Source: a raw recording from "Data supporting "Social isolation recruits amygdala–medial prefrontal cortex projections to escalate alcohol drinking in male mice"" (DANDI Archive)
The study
The authors image neurons of the basolateral amygdala (BLA) or medial prefrontal cortex in male mice, before or during social isolation, in a cued two-bottle drinking task or a resident-intruder task. They ask how isolation and the amygdala-prefrontal pathway affect alcohol drinking and neural responses to alcohol and social contact.

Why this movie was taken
It is one of many recordings, here a cued session with 15% alcohol versus water before isolation, in freely moving mouse Cohort16-M3-4. In this task a light signals about a minute of bottle access, but cue and lick times could not be aligned to this movie. BLA neurons carry GCaMP7f (brighter when a neuron is active), seen by one-photon miniscope through an implanted GRIN lens. Left: background-filtered fluorescence. Right: each pixel minus its 25th percentile in this clip, a difference and not dF/F; black is -3.0 and white +37.6 raw units. The 59.7 s clip has 200 frames, each averaging 3 raw frames, about 0.3 s apart. It is an excerpt not chosen for its content. The source looks spatially band-pass filtered; motion and bleaching were not corrected. Spatial scale is not recorded; the view may be rotated or mirrored.

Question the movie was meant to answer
Which BLA cells, if any, change in fluorescence during this part of a drinking session, when, and are changes shared between cells?

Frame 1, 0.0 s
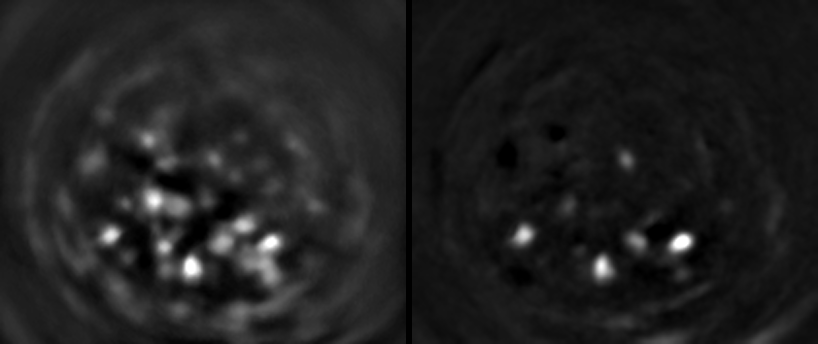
The basolateral amygdala is built mainly of glutamatergic principal neurons, with a minority of local GABAergic interneurons that keep their firing sparse. From other work, these principal cells receive sensory and internal-state input and project to targets such as medial prefrontal cortex and nucleus accumbens, helping assign value to cues and rewards such as alcohol. When a neuron fires, calcium enters through voltage-gated channels and binds GCaMP7f, so a burst of spikes becomes a fluorescence rise that outlasts it, typically by around a second. The recording asks which cells become active during a session offering alcohol or water before isolation, and whether they do so together; licks and cues cannot be placed on this clip.

As the clip opens, a small subset of cells is already raised: three somata stand well above their own low level for the clip, and a few others, including one set apart from this group, are modestly elevated. They probably fired just before or at the start. Several equally bright neurons in the filtered view nearly vanish in the difference view, so their brightness reflects steady indicator or resting calcium rather than a present rise. Sparse, scattered activity fits the amygdala, but one frame cannot show whether these cells are coupled. A dark patch is a site dimmer than its own 25th percentile for the clip; a cell that is raised for much of a clip sets that reference high, so dark patches are not evidence of inhibition.

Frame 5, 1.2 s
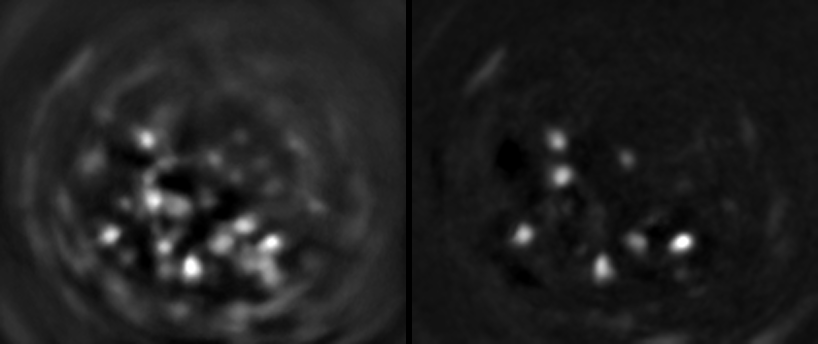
Two neighbouring BLA neurons become active while most of the field stays quiet. The outer one begins to rise at about 0.6 s. The one next to it follows roughly a frame later and is at least as bright by 1.2 s. Both climb over several frames rather than in one step, so they probably fire short spike trains that load calcium faster than it can be pumped out. The near-coincidence could reflect shared input, local excitation or chance; one paired event cannot decide. An elongated streak at the field edge also brightens from about 0.9 s, but the tissue shifts by only a few percent of a soma's width and these compact somata brighten with no matching dark flank, so movement is an unlikely cause; the streak itself may be out-of-focus activity.

The three neurons bright at the start dim little, and the isolated cell fades slightly. Such slow decline suggests continuing spikes or slow calcium clearance, rather than only one brief burst just before the clip.

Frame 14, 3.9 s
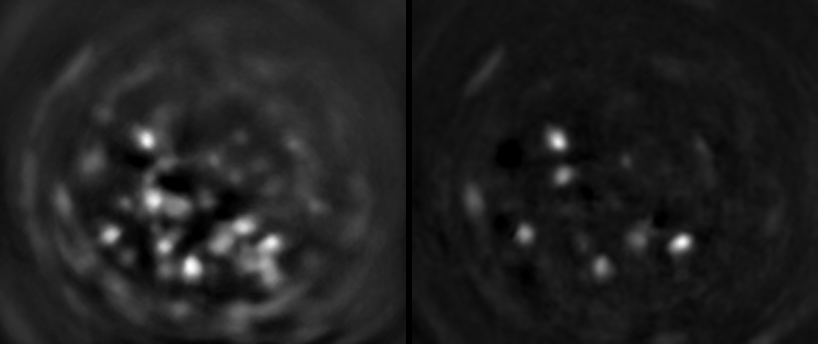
The two neighbouring BLA neurons now part ways, so their near-simultaneous start did not lead to matched activity. The outer cell keeps loading calcium until 2.1 s and has lost only about a seventh of its rise by 3.9 s. Its neighbour peaks sooner, at 1.5 s, and loses about 40% over the same interval. A shared input may have triggered both, with the outer cell probably firing longer, but independent firing or different clearance rates fit as well.

Among the cells raised at the start, calcium is mainly clearing. Two of the bright neurons have fallen to roughly half their opening excess, the third keeps about three quarters, and the isolated cell is also down to about half. From other work, GCaMP7f reports brief events faster than these multi-second declines, so tapering spikes or slow calcium clearance probably sustain them.

One new source joins. Near the field margin an elongated cell begins to rise at 3.3 s and has climbed for three frames in a row by 3.9 s. It brightens with no matching dark side, so it is probably a newly active neuron stretched by the lens edge rather than tissue movement.

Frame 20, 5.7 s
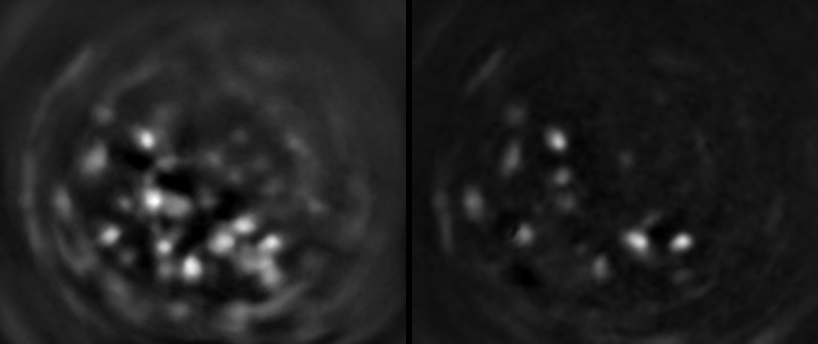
Activity now passes to different neurons: most cells active earlier are slowly clearing calcium while others join at staggered times. The clearest response comes from a neuron beside one of the brightest cells. It was only weakly raised until 5.1 s, begins to climb at 5.4 s and is among the brightest by 5.7 s. Such a steep rise suggests a fresh spike burst. Its bright neighbour keeps declining through this rise, so the two are not rising together.

Earlier, a neuron near the field margin, dark until 3.9 s, begins to brighten at 4.2 s and climbs in every frame to about 5.1-5.4 s. Its rise spans four frames and is about half as large as that of the outer cell of the first pair, so this is a calcium transient from a cell that had been quiet, not a displaced edge. Farther along that margin, the elongated source that started at 3.3 s levels off at 4.2 s and holds. A fainter central cell steps up at 5.1 s and also holds.

Staggered onsets argue against one synchronous volley, though a shared input with different delays remains possible.

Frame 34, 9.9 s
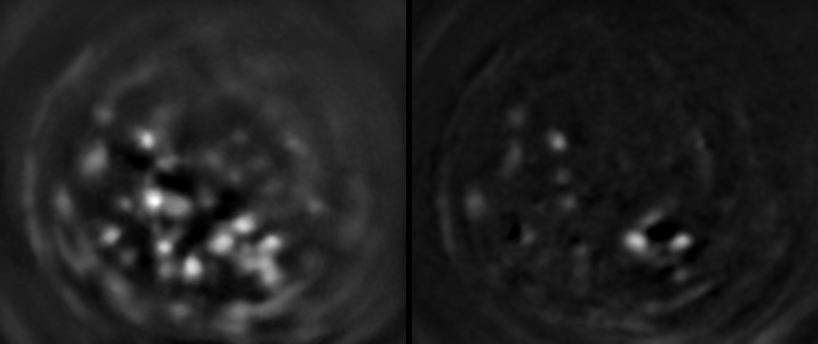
The neuron that joined at 5.4 s keeps loading calcium until about 6.3-6.6 s, then fades slowly while staying among the brightest cells at 9.9 s. This fits a spike burst followed by weaker firing, although slow clearance of a heavily loaded cell could look the same. Its bright neighbour shows no matching rise and only a mild overall decline, so this burst did not recruit it.

One more cell joins. A faint neuron near the field margin, beyond the marginal cell that rose at 4.2 s, starts at about 5.4 s, peaks at 6.3 s and then loses half of its rise in about 4 s. Its rise overlaps the main burst across the field, which could be shared input or chance.

Most other raised BLA neurons are clearing calcium at different rates. A lower cell loses most of its visible excess by about 8.4-9 s and the upper bright cell dims gradually, while the faint central cell holds nearly steady.

The deepening dark patch between the bright pair probably isn't inhibition: it overlaps a steadily bright neuron, has a bright rim on one side, and comes and goes within single frames, suggesting slight local tissue shift, though a real calcium drop is possible.

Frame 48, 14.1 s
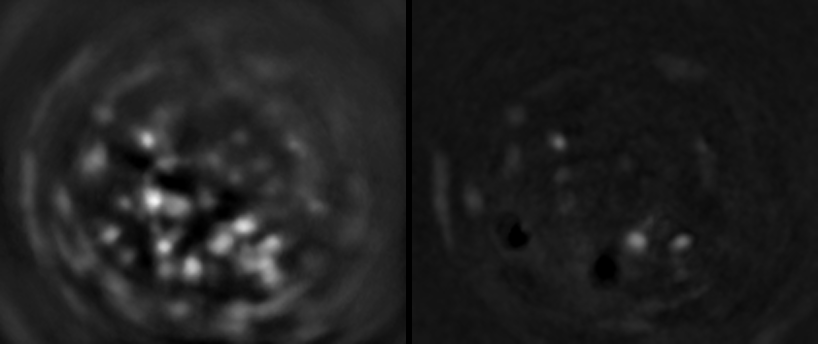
No BLA neuron visibly starts a burst in this interval; the cells that fired earlier go on losing calcium. A bright neuron in the lower cluster and a second near the field margin, both strongly raised when the clip opened, turn dark in the difference view from about 11 s and deepen through 14.1 s. Neither shows a sudden drop: each has declined smoothly since 0 s and simply passes below its own 25th percentile at about 10.5 s. The dark patches therefore mark the late part of a long decay in cells that are raised for much of the clip, and do not show inhibition or a new loss of drive. Both patches overlap somata and persist after the edge streaks weaken, so they are not sideways tissue shift.

Such a long decline could come from firing that tapers over many seconds or from slow calcium clearance; fluorescence alone cannot separate these.

The bright pair fades gradually, as does the upper cell. The dark patch between the pair comes and goes and is almost gone by 14.1 s, supporting slight movement there. Diffuse signals newly visible near the field edge lack a compact soma shape, so no new cell clearly joins.

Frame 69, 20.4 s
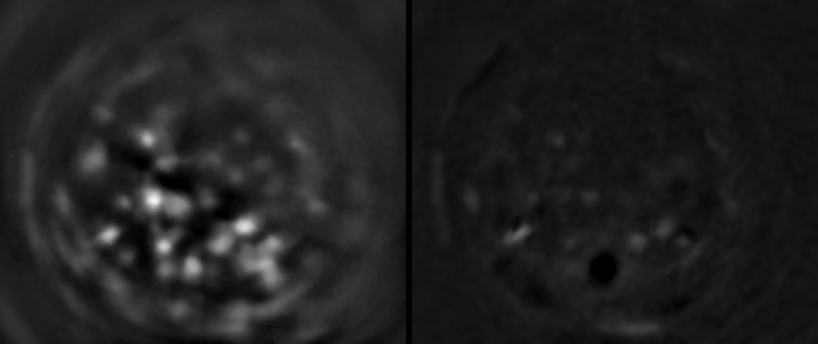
The marginal neuron fires again, while the lower-cluster neuron goes on losing calcium. The marginal cell keeps sinking until 19.5 s, starts to rise at 19.8 s and has regained by 20.4 s nearly as much signal as it lost over the preceding 12 s. A rise packed into three frames in one compact soma, with no matching dark side, points to a fresh spike burst; tissue movement near the bright pair at this moment is far too small to produce it. It looks streak-like only because part of the soma has not yet climbed out of its dark patch.

The lower-cluster neuron stays dark and is still declining slowly, the tail of the decay that began before 0 s. The difference view is clipped at black, but the filtered view shows it at its lowest level so far. No fresh loss of drive is needed to explain it. One cell firing while the other goes on declining shows that they were not started by a single input at the same instant.

The bright pair and the upper cell continue clearing calcium and are only weakly raised. The dark patch between the pair returns at 18.3 s beside a bright rim, again pointing to slight displacement.

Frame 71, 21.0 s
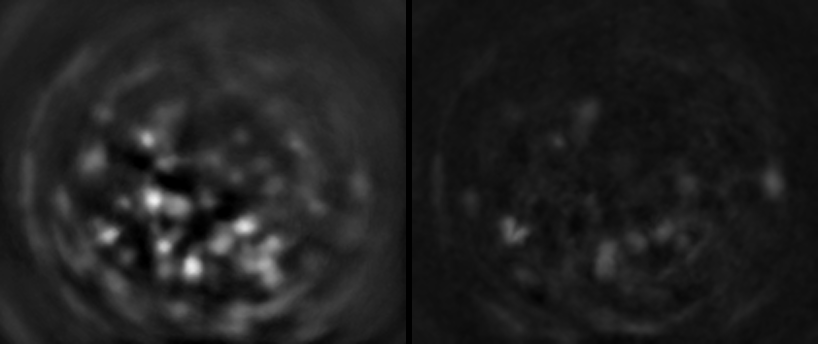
At least seven BLA sources become active within two frames, the clearest shared event so far. The lower-cluster neuron ends its long decline: it brightens at 20.7 s and is raised by 21.0 s. The second lobe of the marginal signal switches on beside the neuron that fired 0.9 s earlier, giving the site its V shape, so two apposed cells are now active there. At the opposite margin a cell starts at 20.7 s and is clearly raised by 21.0 s. A compact soma on that side, a diffuse upper patch, part of the adjacent group and, more weakly, an elongated source near the V-shaped site step up by 21.0 s.

These sites brighten as spots with no matching dark side, and the bright pair and the upper cell barely change. A sideways shift or a change of focus should have altered those bright somata too, so shared activity is the better reading. A common excitatory input or release from local inhibition could explain it, and the first marginal lobe may have received the same drive slightly earlier. Recruitment is selective, because most bright somata do not join. Without cue or lick times the trigger is unknown.

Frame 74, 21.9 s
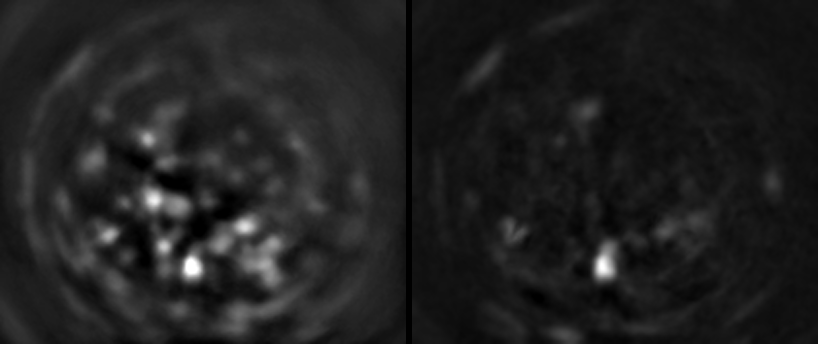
The lower-cluster neuron now pulls away from the other cells raised at 21.0 s, so the brief shared event narrows to one strongly active cell. Its calcium climbs in every frame and by 21.9 s it is the brightest site in the difference view, with the soma brightening in place in the filtered view. A rise over about 0.9 s fits a sustained spike train, loading calcium faster than the cell can clear it. Nothing here tells whether new excitation or release from inhibition set it off.

The others follow different courses. The cell on the opposite margin and both lobes of the V-shaped site already fade, the diffuse upper patch peaks near 21.6 s, and the adjacent group and an edge streak keep rising through 21.9 s. Cells that start together but peak at different times are hard to explain by one shift of the tissue. They probably received a common input that was brief or weak for most of them, with each cell firing for its own length of time.

The lower-cluster signal starts elongated because a fainter extension beside the soma rises with it; the extension peaks near 21.6 s while the soma continues upward, so it is probably an adjacent cell or process.

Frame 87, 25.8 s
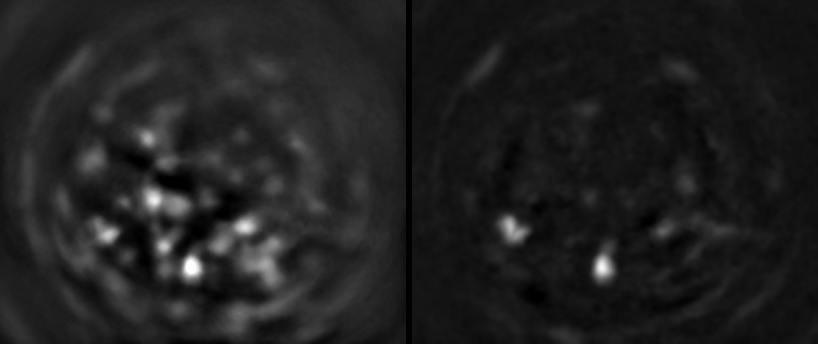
The lower-cluster neuron moves from loading calcium to clearing it, and the marginal pair becomes active about 2 s after that peak. The lower neuron is strongest around 22.5 s, though white clipping may hide its exact peak, and then dims slowly, staying bright at 25.8 s. A fall this slow suggests tapering spikes or slow clearance rather than an abrupt stop alone. The narrow extension beside it fades sooner than the main body, which fits an adjacent cell or process with its own calcium time course.

At the V-shaped marginal site the two lobes fire in turn. Both fade until about 24.3 s; one lobe steps up alone at 24.6 s, then from 25.5 s the other rises and by 25.8 s both are climbing. They brighten without a matching dark side, so fresh spike bursts are more likely than movement. In the same frame as the second lobe's start, 25.5 s, the compact soma across the field makes a small rise and a faint source at the upper margin appears, which suggests a weak shared input.

The lower-cluster neuron declines while the marginal pair rises, which argues against one drive controlling both here.

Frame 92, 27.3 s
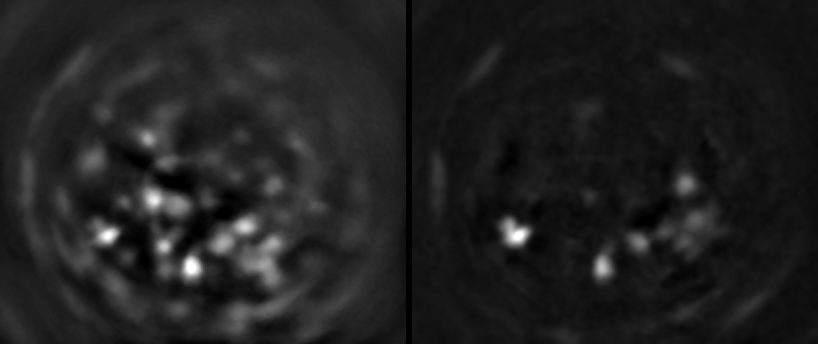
Activity now spreads to more BLA neurons, in staggered steps rather than one volley. At the V-shaped marginal site, one lobe peaks at about 26.1 s while the other keeps loading calcium until about 27.0 s, so the two lobes again behave as separate cells. Across the field, the compact soma that had risen slightly at 25.5 s jumps between 26.7 and 27.0 s, and part of the adjacent group rises with it.

At 27.3 s both members of the bright pair that was raised during the first 20 s become active again in the same frame. At 5.4 s only one of them had fired, so their pairing is not fixed. An elongated source near the V-shaped site brightens in that frame too. All brighten in place as spots with no matching dark side, so fresh spike bursts are probable and tissue movement is a poor explanation, even though the dark patch near the pair changes.

The lower-cluster neuron keeps clearing calcium meanwhile, so the recruitment is selective. Common input reaching cells at different delays, arriving about 0.3-0.6 s apart, is possible.

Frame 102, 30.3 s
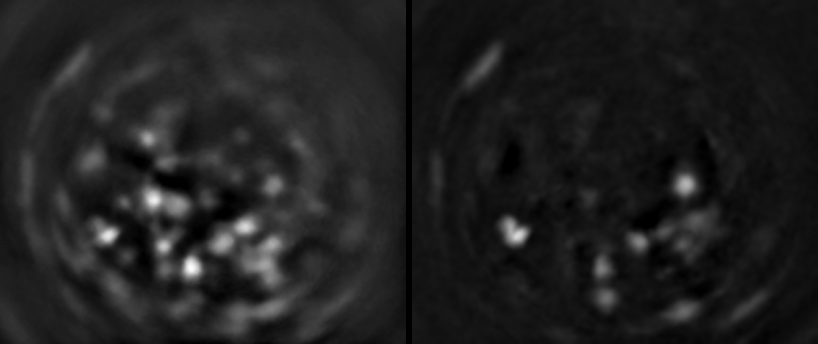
The BLA neurons recruited near 27 s mostly clear calcium now, and one fires again while its neighbours do not. The bright pair rises in step and peaks together at about 27.6-27.9 s, then both fade. Their matching rise fits brief shared input, in contrast to 5.4 s, when only one of the two fired. The compact soma across the field dims until 29.7 s, then brightens sharply by 30.3 s, to its highest level so far. It brightens in place in the filtered view, so a fresh spike burst is likely.

A round cell beyond the lower-cluster neuron is almost flat until 29.1 s, rises over two frames to a peak at 29.7 s and then begins to fade. A faint source nearer the field edge and an edge streak rise with it. This sharp rise and slow decline in a compact spot, with no dark flank, fit a newly active neuron far better than a tissue shift. Three or more sources starting within about a second suggest a second, weaker shared drive.

At the V-shaped marginal site, the brighter lobe fades steadily while the other makes a small fresh rise at 29.1 s, supporting two apposed cells.

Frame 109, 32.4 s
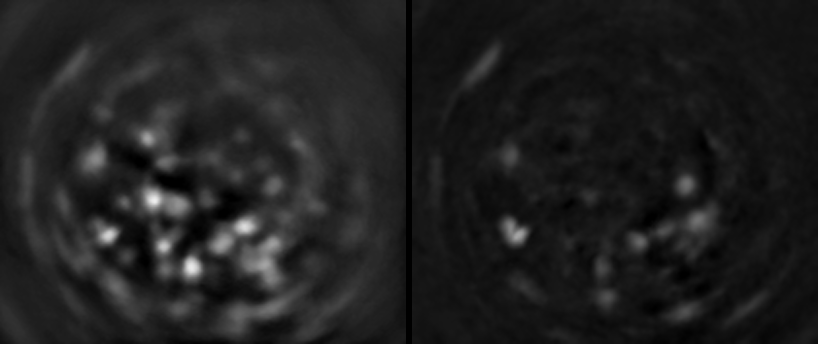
A BLA neuron near the margin becomes active again while most recently active cells clear calcium. It last fired at 4.2-5.4 s and had been declining slowly since, so its dark patch, on the far side of the field from the compact soma that fired at 30.3 s, marks the end of that decay rather than inhibition. The patch persists through 31.5 s, weakens at 31.8 s and is a raised signal by 32.4 s. The soma brightens in the filtered view with no matching dark side while neighbours hold position, so a fresh burst is likelier than displacement or refocusing.

The compact soma dims steadily after 30.3 s, as expected when a burst ends. The V-shaped pair and the lower-cluster neuron also fade. One spot in the group beside the compact soma instead steps up at 30.9 s and then holds, and the elongated source near the margin makes a similar small step in the same frame. Both then stay raised or decay slowly, as calcium signals do, so weak shared input to these two is possible. These opposing changes suggest local differences in drive.

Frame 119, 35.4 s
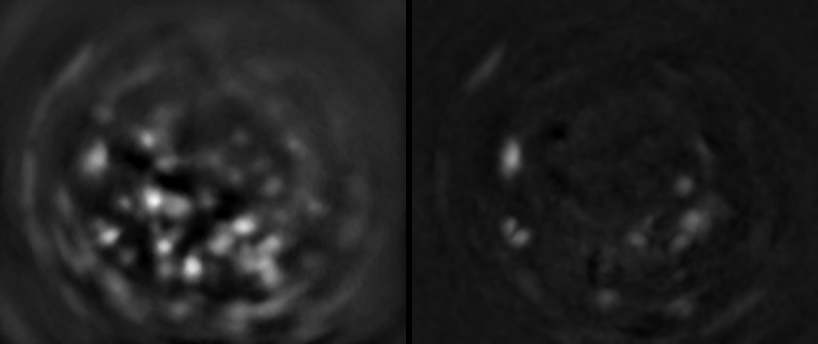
One BLA neuron, the marginal cell that began to rise at 32 s, now dominates while most others clear calcium. Its signal climbs steadily from 32.4 s to about 33.9 s and then holds through 35.4 s. The soma brightens in place in the filtered view, so a sustained spike train that later balances calcium clearance is likely. A rise this gradual, confined to one soma, makes displacement a poor explanation. New excitation and release from inhibition remain equally possible.

The compact soma across the field keeps dimming. The lower-cluster neuron has lost nearly all its visible excess by 35.4 s, but it is still declining and remains above the lowest level it reached near 20 s, so its decay is not finished. The round cell beyond it fades more slowly over this interval, which supports a separate source. As the V-shaped signal dims, it resolves into two spots, further supporting two apposed cells.

A dark patch over a bright soma near the active cell flickers and deepens at 35.4 s. Paired bright and dark fringes appear on many somata at about 34.8-35.4 s, so slight tissue movement explains this patch better than inhibition.

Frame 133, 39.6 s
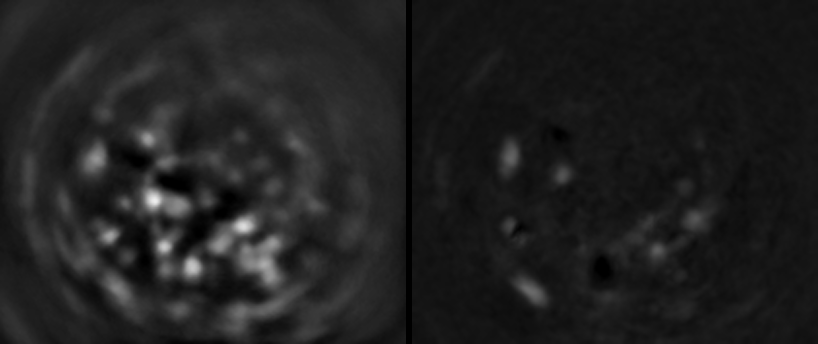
Most BLA neurons active at 35.4 s now clear calcium, while two other compact sites activate about 0.9 s apart, so activity again moves between cells rather than rising as one volley. The formerly dominant marginal neuron dims gradually from 36 s. Near it, the inner cell of the pair that fired together at about 0.6-0.9 s fires again: it starts at 37.5 s, peaks at 37.8 s and then fades. Its rise is about half as large as the first, yet it falls to half in the same 3.6 s. The outer cell of that pair stays quiet, so the two are not locked together. Another spot flares from 38.4 to 38.7 s among the cells across the field and is already weaker at 39.6 s, also suggesting a short burst.

The lower-cluster neuron looks dark again, unsteadily until 38.1 s and then more deeply, but this continues the decline that began after its burst near 22 s and needs no new inhibition. The round cell beyond it goes on fading too. The elongated source near the margin strengthens in steps from 39.0 s with no matching dark side, which suggests fresh firing rather than a shift of the tissue.

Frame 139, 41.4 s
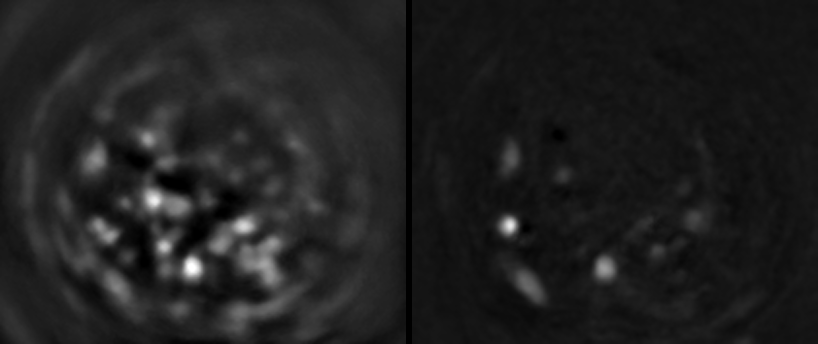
Three BLA sources start within about a second while most other raised cells slowly clear calcium. In the V-shaped marginal pair, one lobe begins to rise at 40.2 s and climbs in every frame to 41.1 s, so it is probably firing a short spike train. It emerges in the filtered view as a separate spot beside its steadier partner, strong support for two apposed cells. The elongated source near it steps up again at 40.5-40.8 s.

The lower-cluster neuron stays at the end of its long decline through 40.8 s, turns modestly raised by 41.1 s and climbs further by 41.4 s, brightening in place. A fresh burst explains this well.

The V-shaped site also led this neuron by about 0.9 s near 20-21 s, so delayed shared input or a polysynaptic link is possible. However, it was the other lobe that led then, while the lobe leading now started together with the lower neuron at 20.7-21.0 s. The V-shaped site also rose at 25.8 s while the lower neuron was declining, so any coupling is not fixed, and two matches could be chance.

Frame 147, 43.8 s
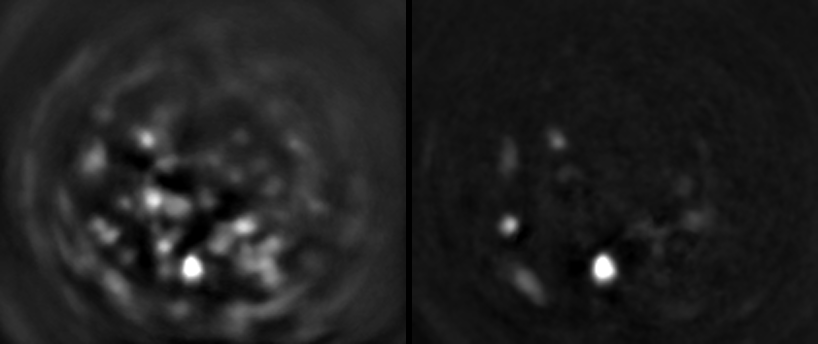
The lower-cluster neuron now dominates the field, as a strong burst builds into sustained activity. Its calcium climbs between 41.4 and 42.3 s and stays very high through 43.8 s. The soma brightens in place, so a prolonged spike train that keeps pace with calcium clearance is likely, although white clipping could hide a further rise or an early decline. The dark halo growing around it is probably a band-pass filtering effect, not inhibition of its neighbours.

The active lobe of the V-shaped pair slowly clears calcium meanwhile. If shared input started both cells, it did not set how long each fired.

Near the formerly dominant neuron, the outer cell of the pair that fired together at about 0.6-0.9 s fires again. It is at its floor, seen as a dark patch, until 43.2 s, starts up at 43.5 s and is clearly raised by 43.8 s, brightening as a compact spot. Its partner fired about 6 s earlier and only declines now, so each can fire alone. The compact soma across the field makes a small rise in the same frame, 43.5 s, so a weak shared input is possible. No broad volley accompanies the dominant response.

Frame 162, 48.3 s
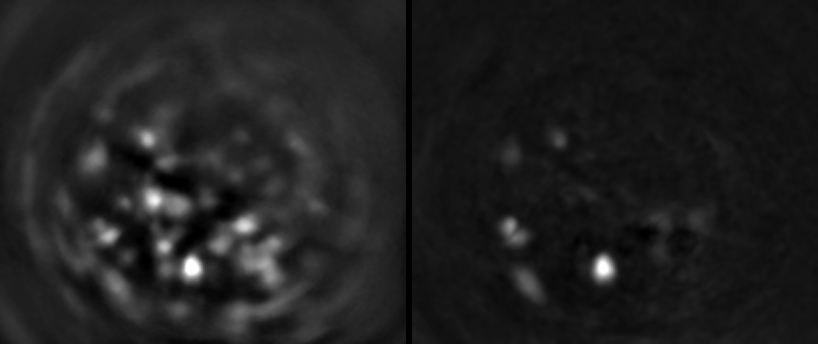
The second cell of the V-shaped marginal pair becomes active while its partner continues clearing calcium. Its site darkens beside the active lobe from 43.8 s and stays low through 47.4 s, then turns modestly raised by 48.3 s as the soma brightens in the filtered view. The low is the tail of its own smooth decline since 27 s, so it does not show inhibition by the neighbouring lobe; the rise from 47.7 s is a fresh spike burst. The separate time courses strongly support two apposed cells.

The lower-cluster neuron stays dominant, but its bright area slowly shrinks. It is probably firing less rather than stopping abruptly, and it does not respond visibly when the marginal cell turns on.

The outer cell near the formerly dominant neuron completes the burst that began at 43.5 s. It peaks at 44.1 s, at about half the size of its response at 2 s, then clears calcium over several seconds and is still raised at 48.3 s. The elongated marginal source makes a small step at 44.1 s as well. Across the field, the first bright pair sits near its floor, and the weak dark patches there are small compared with its earlier bursts.

